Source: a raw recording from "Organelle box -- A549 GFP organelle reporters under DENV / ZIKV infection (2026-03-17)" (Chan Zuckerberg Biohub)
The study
Live A549 human lung adenocarcinoma cells, each well carrying one GFP-tagged organelle marker (NPM1, H2BC21, ACTB, SLC3A2 or G3BP1), were imaged in 3D every 6 h on a spinning-disk confocal, in two uninfected wells, one Dengue-virus well and one Zika-virus well. Filming began a few hours after virus was added to the infected wells; no dose is given.

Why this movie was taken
It is one uninfected control field (well B3), a baseline for the infected ACTB wells; nobody chose it for what it shows. Left: GFP-tagged ACTB, a marker for the actin cytoskeleton, as a maximum projection that may not span the whole cell depth. Right: label-free phase of the same field, one plane, reconstructed from brightfield. There are 5 frames, at 0, 6, 12, 18 and 24 h after the first; 0.353 µm per pixel before reduction for display. Contrast is fixed, with gamma 0.7; the brightest parts can saturate. Bleaching, drift and focus are uncorrected. Cells can move, divide or detach unseen between frames. No channel marks nuclei, membranes or infection. Fields of one well may overlap and are not independent replicates.

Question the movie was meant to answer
Without virus, do the number, arrangement and shape of the cells and their GFP-ACTB signal change over 24 h, and if so how?

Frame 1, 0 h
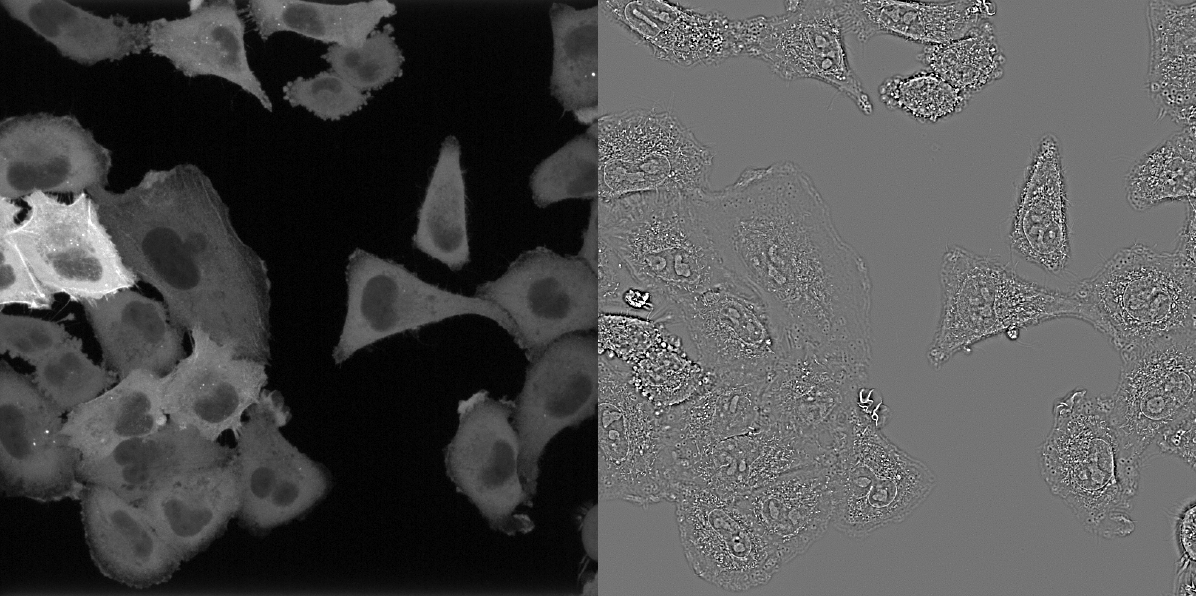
A549 cells are lung-carcinoma epithelial cells that crawl, divide and cling loosely to neighbours, and their shape depends on β-actin cycling between soluble monomer and filaments. Branched filaments push out lamellipodia, bundles form filopodia, and myosin-bound stress fibres pull against adhesions. GFP-ACTB reports both pools, so diffuse signal is largely monomer or unresolved fine filaments, while lines and bright edges mark bundled or dense actin. This uninfected field sets how much growth, movement and actin remodelling happens without virus, against which Dengue or Zika effects can be judged.

At this point the population is subconfluent and mostly well spread. About 28 cells form a packed island, smaller groups and a few singles over roughly half the field, with open substrate to move or divide into. Most cells hold GFP-ACTB diffusely in the cytoplasm and much less in the nucleus, which stands out dark; phase shows nucleoli inside many nuclei. The large flat cell at the island's edge carries fine bundles parallel to its free margin, probably a broad, slow lamella. Its very bright neighbours have thick bundles and spiky borders, and probably express more tagged actin. Two pairs of small, blebby cells lie side by side, possibly sisters respreading after division. The tapered cells look polarized, but one frame cannot show migration. Several nuclei are lobed or paired, plausible in this aneuploid line.

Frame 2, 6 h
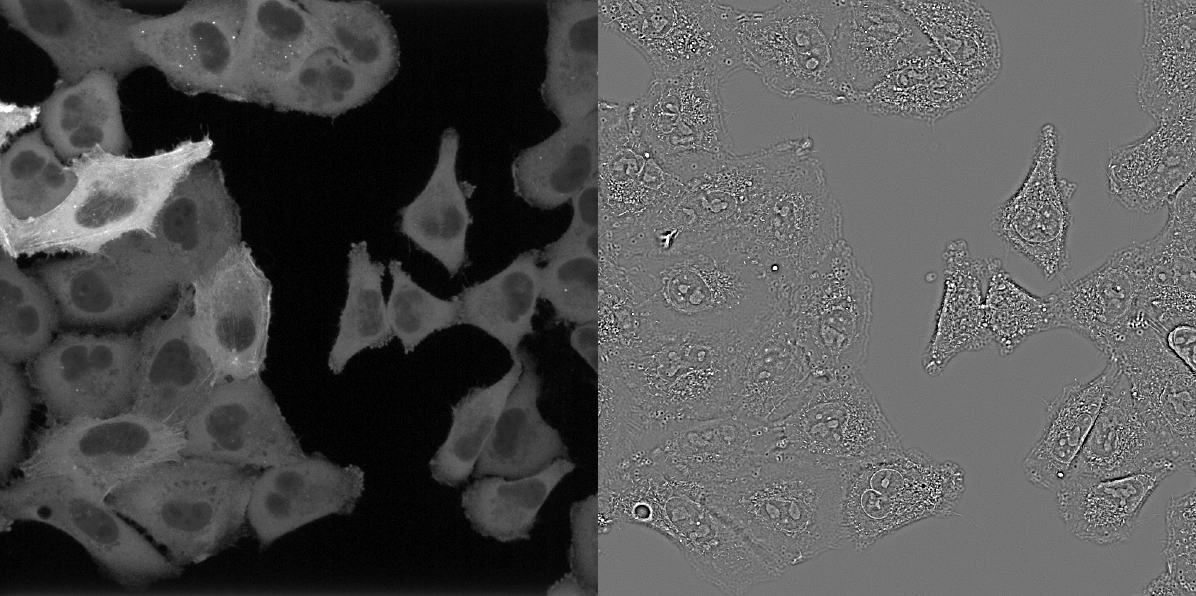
Over these 6 h the uninfected cells keep growing, spreading and rearranging. The triangular cell beside the island has given way to two small cells lying side by side at the same site, most likely daughters of a division that fell between frames. The cluster of three cells near it may also include a new division or an arrival; tracking there is uncertain.

A strongly GFP-ACTB-positive cell, probably one of the earlier bright pair, has stretched toward open substrate. Its bundles now run along its long axis to a tip with fine spikes, consistent with stress fibres pulling between adhesions. A neighbour at the free edge also carries bundles along its margin. The broad flat cell is no longer recognisable; it may have contracted, divided or been overlapped.

The upper group, ragged and blebby before, has spread into a cohesive sheet with a smoother rim. The isolated tapered cell stayed nearly in place, so its shape did not predict net migration.

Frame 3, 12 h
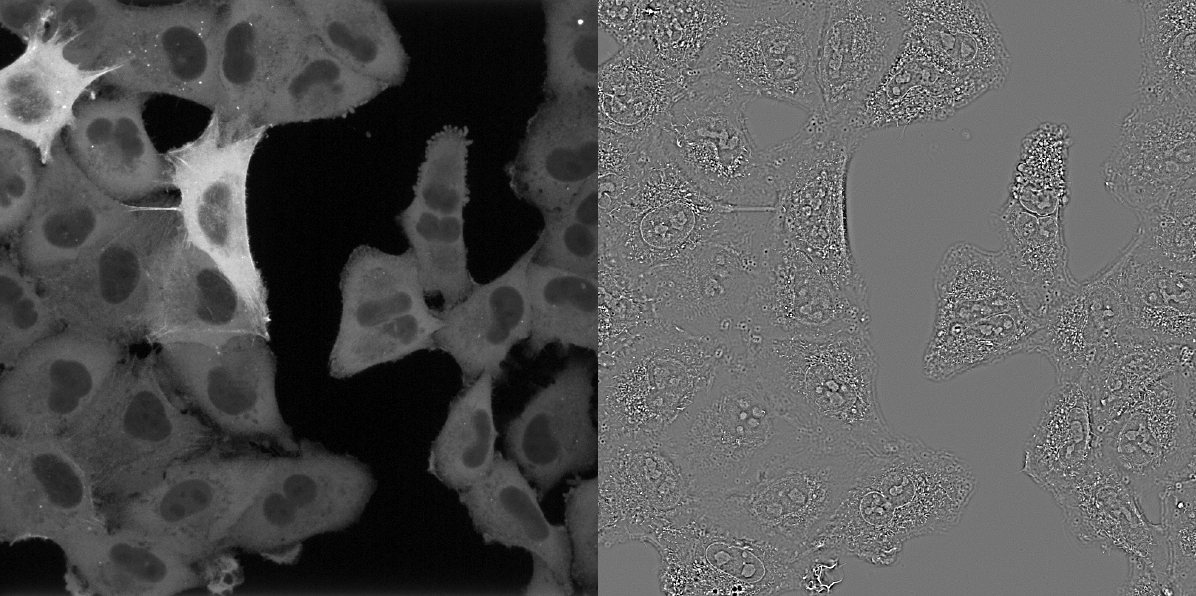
The island is closing its gaps largely because cells crawl and spread: covered substrate rose from about 60 to 71% while the number of cells or nuclei in view hardly changed, at about 34. The strongly GFP-ACTB-positive cell has probably moved about 40 µm, two nuclear lengths, toward the side its tip faced at 6 h, and now lies along the free edge, bridging to the upper sheet and enclosing a small pocket of bare substrate. Its smooth, inward-curved free margin suggests an edge held taut by actomyosin between adhesions at its ends, as in other cells (PMC8391736). The straight actin-rich strand behind it is probably a retraction fibre, left where adhesion outlasted withdrawal. A second bright cell, barely in view before, has spread pointed processes.

The two small cells at the island's flank now look like one broad body with two nuclei. They may be tightly apposed or overlapping, or sisters whose cytokinesis is incomplete; what is in doubt is their separation, not the nuclear division. The tapered cell's site now holds a thick, blebby-edged cell end to end with a flatter one, each with a nucleus and divided by a sharp edge in phase. Together they keep the parent's outline at its tip, so daughters respreading in its footprint are more likely than a neighbour moving in. A blebby body at the lower margin may be a dying cell.

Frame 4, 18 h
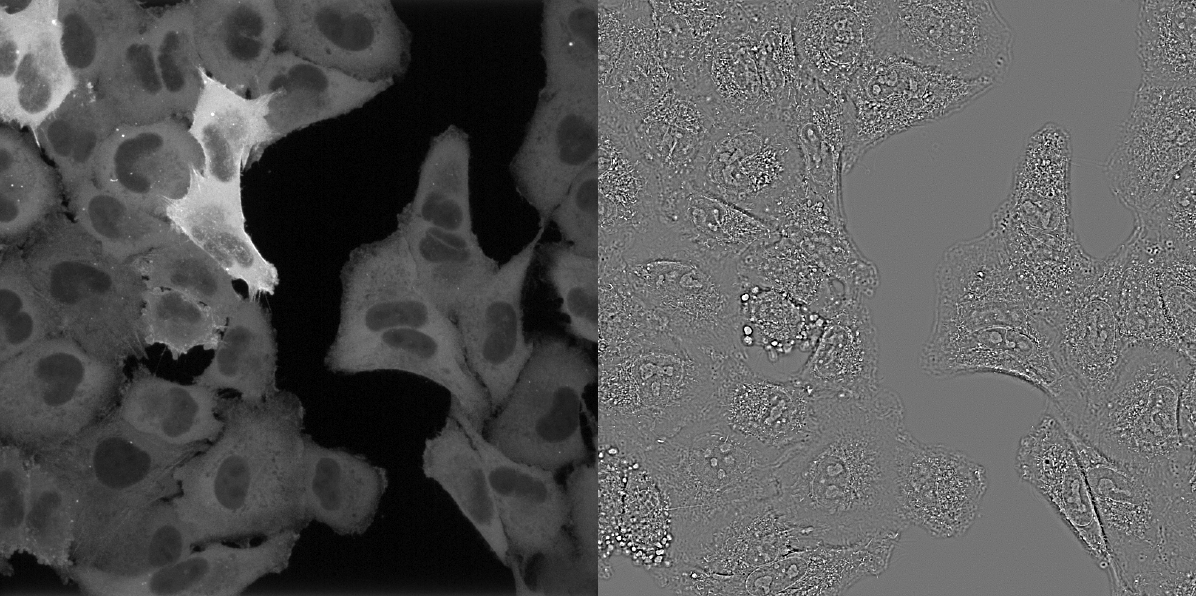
Division now adds visibly to the island: about 41 cells or nuclei are in view against about 34 at 12 h. Where one strongly GFP-ACTB-positive cell spanned the free margin, two lie end to end with one nucleus each. Their total signal is only about a fifth above that of the single cell, as expected if daughters shared the parent's tagged actin; a neighbour of similar brightness would have added more, though the division itself was missed. The lower cell has a ruffled, spiky tip, probably a protruding front. At the island's lower corner, where a spread cell with one nucleus lay, two compact, strongly blebbing cells sit side by side, also probable sisters. The straight strand is gone and cells have covered the enclosed pocket of bare substrate.

A new gap has opened deeper in the island, beside a compact cell with an actin-rich, spiky rim and beaded, bleb-like borders in phase. It may be respreading after mitosis, or contracting under stress; its intact-looking nucleus does not decide between these.

Across the gap, the tapered cell's group has spread and its ragged tip has smoothed. Two nuclei still lie side by side in its broad member. GFP-ACTB shows no clear border between them, but phase shows a curved line there, so they may be binucleate or two overlapping sisters. The blebby body at the lower margin is gone, so its death remains unconfirmed.

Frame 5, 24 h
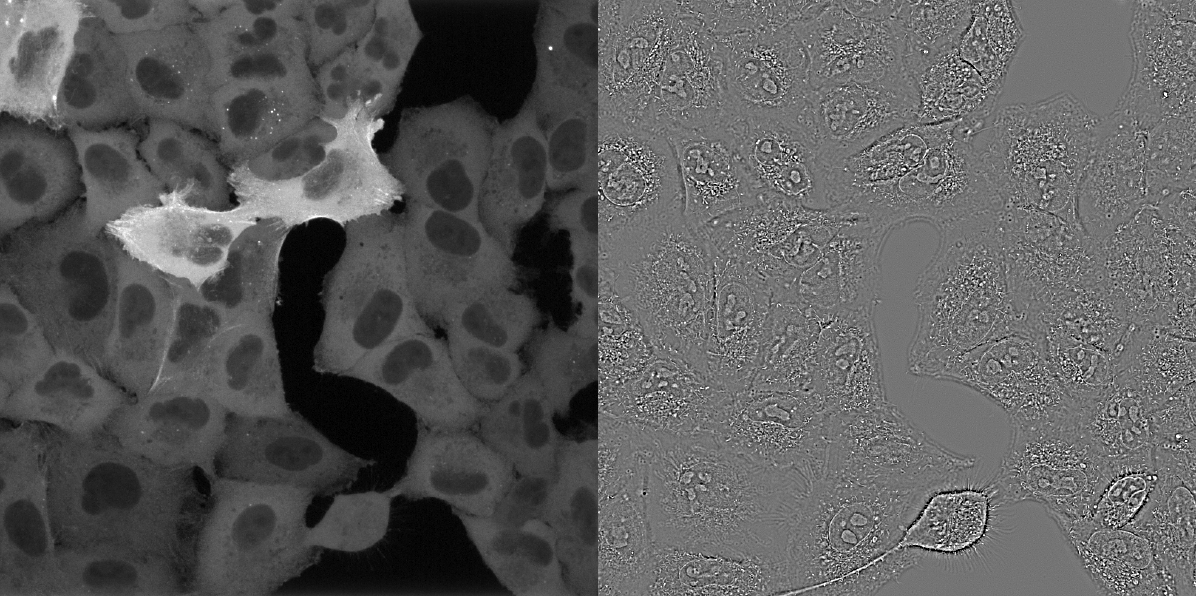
The two cell groups have now joined, and crowding is the main change in this uninfected field, with cells covering about 87% of it. One strongly GFP-ACTB-positive cell, probably the upper of the 18 h pair, has crossed the gap by nearly 40 µm and reached the opposite group, leaving a narrow channel of bare substrate. Its smooth, arched margin over the channel, between spiky bundled ends, again suggests contractile actin held at adhesions. The lower cell, despite its ruffled tip, probably stayed within the island and now has a deeply lobed or double nucleus, so the pair did not advance together. Dimmer cells have filled the gap deeper in the island, which fits respreading of the compact cell, though I cannot identify it now.

Across the channel, the paired nuclei have moved apart and a border now runs between them in both GFP-ACTB and phase, favouring sisters that separated or overlapped earlier over a stable binucleate cell. Near the lower margin, where a flat nucleated cell lay at 18 h, a refractile teardrop cell has radial fibres and a long tail. Its GFP-ACTB no longer leaves a dark nucleus, which fits a broken-down nuclear envelope and mitotic rounding. No chromosome plate is visible, and retraction fibres also form when interphase cells detach (PMC10165398), so mitosis is probable rather than certain.

Over 24 h, cell number and coverage both rose about 1.7-fold and actin rearranged locally, while the diffuse GFP-ACTB signal of ordinary cells stayed nearly constant.

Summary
A549 cells spread, crawl and divide by remodelling actin. Branched filaments push edges forward, while myosin-bound bundles pull against adhesions; this mechanism is known from other work, since GFP-ACTB shows only where actin lies. At 0 h, about 28 cells formed an island, small groups and singles. By 6 h, the ragged upper cells had spread into a smooth-rimmed sheet, and two small cells filled the triangular cell's footprint with the same total GFP-ACTB, most likely its daughters. By 12 h, a strongly GFP-ACTB-positive cell had probably crawled about 40 µm along the island's margin, bridging to the upper sheet and leaving a likely retraction fibre. At 18 h, two similarly bright cells lay there, probably daughters, and a blebbing pair had replaced a spread cell at the island's corner. A gap had opened deeper in the island beside a compact, blebby cell. By 24 h, that gap was filled and a bright cell had reached the opposite group, leaving a narrow channel of bare substrate. Growth and migration thus produced a nearly continuous layer, although 6 h gaps make individual lineages uncertain.

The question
The movie answers largely. Without virus, cell number rose from about 28 to about 48 and covered area from 51 to 87% of the field. Both rose about 1.7-fold, so average area per cell barely changed and the field filled mainly by more cells, through division and perhaps entry from outside. Several pairs occupy a former single cell's place, and a rounded cell without a dark nucleus at 24 h is probably mitotic. Shapes shifted from many isolated, tapered or ragged cells to mostly broad, apposed ones, with large individual variation. GFP-ACTB stayed diffuse and nucleus-poor in most cells; its typical level outside the brightest cells varied by less than about 5% from its 0 h value and ended about 2% lower. Spikes, bundles and arched margins were rearranged locally (6, 12 and 24 h). Bleaching, focus and synthesis could offset one another, so small changes remain open. Two other uninfected fields also filled in, to over 90%, with typical GFP-ACTB levels about 4% higher and 10% lower, so changes of that size are ordinary without virus.

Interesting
Compact, blebby cells occur without virus. Pairs at 0 h had given way to smooth cells by 6 h, and others appeared at 12 and 18 h, often side by side where one cell had been. Some are probably respreading after mitosis, when daughters refill the parent's footprint in other epithelial cells (PMC7614879), and they could mimic virus-induced damage. Confidence is moderate; imaging every few minutes with a DNA dye and a death marker would test it.

Paired or deeply lobed nuclei recur throughout. One pair across the channel seemed to share a body at 12 and 18 h, then had a border between them by 24 h, suggesting sisters that overlapped or separated slowly rather than stable binucleation. Confidence is moderate; a membrane marker, DNA dye and continuous tracking would distinguish these.

The strongest GFP-ACTB cells are often spiky, and one probably bridged two groups. High tagged-actin expression might alter protrusion or adhesion, or bright cells may simply be easier to follow. Confidence is low; tracking cells sorted by GFP level, alongside untagged controls, would test this.

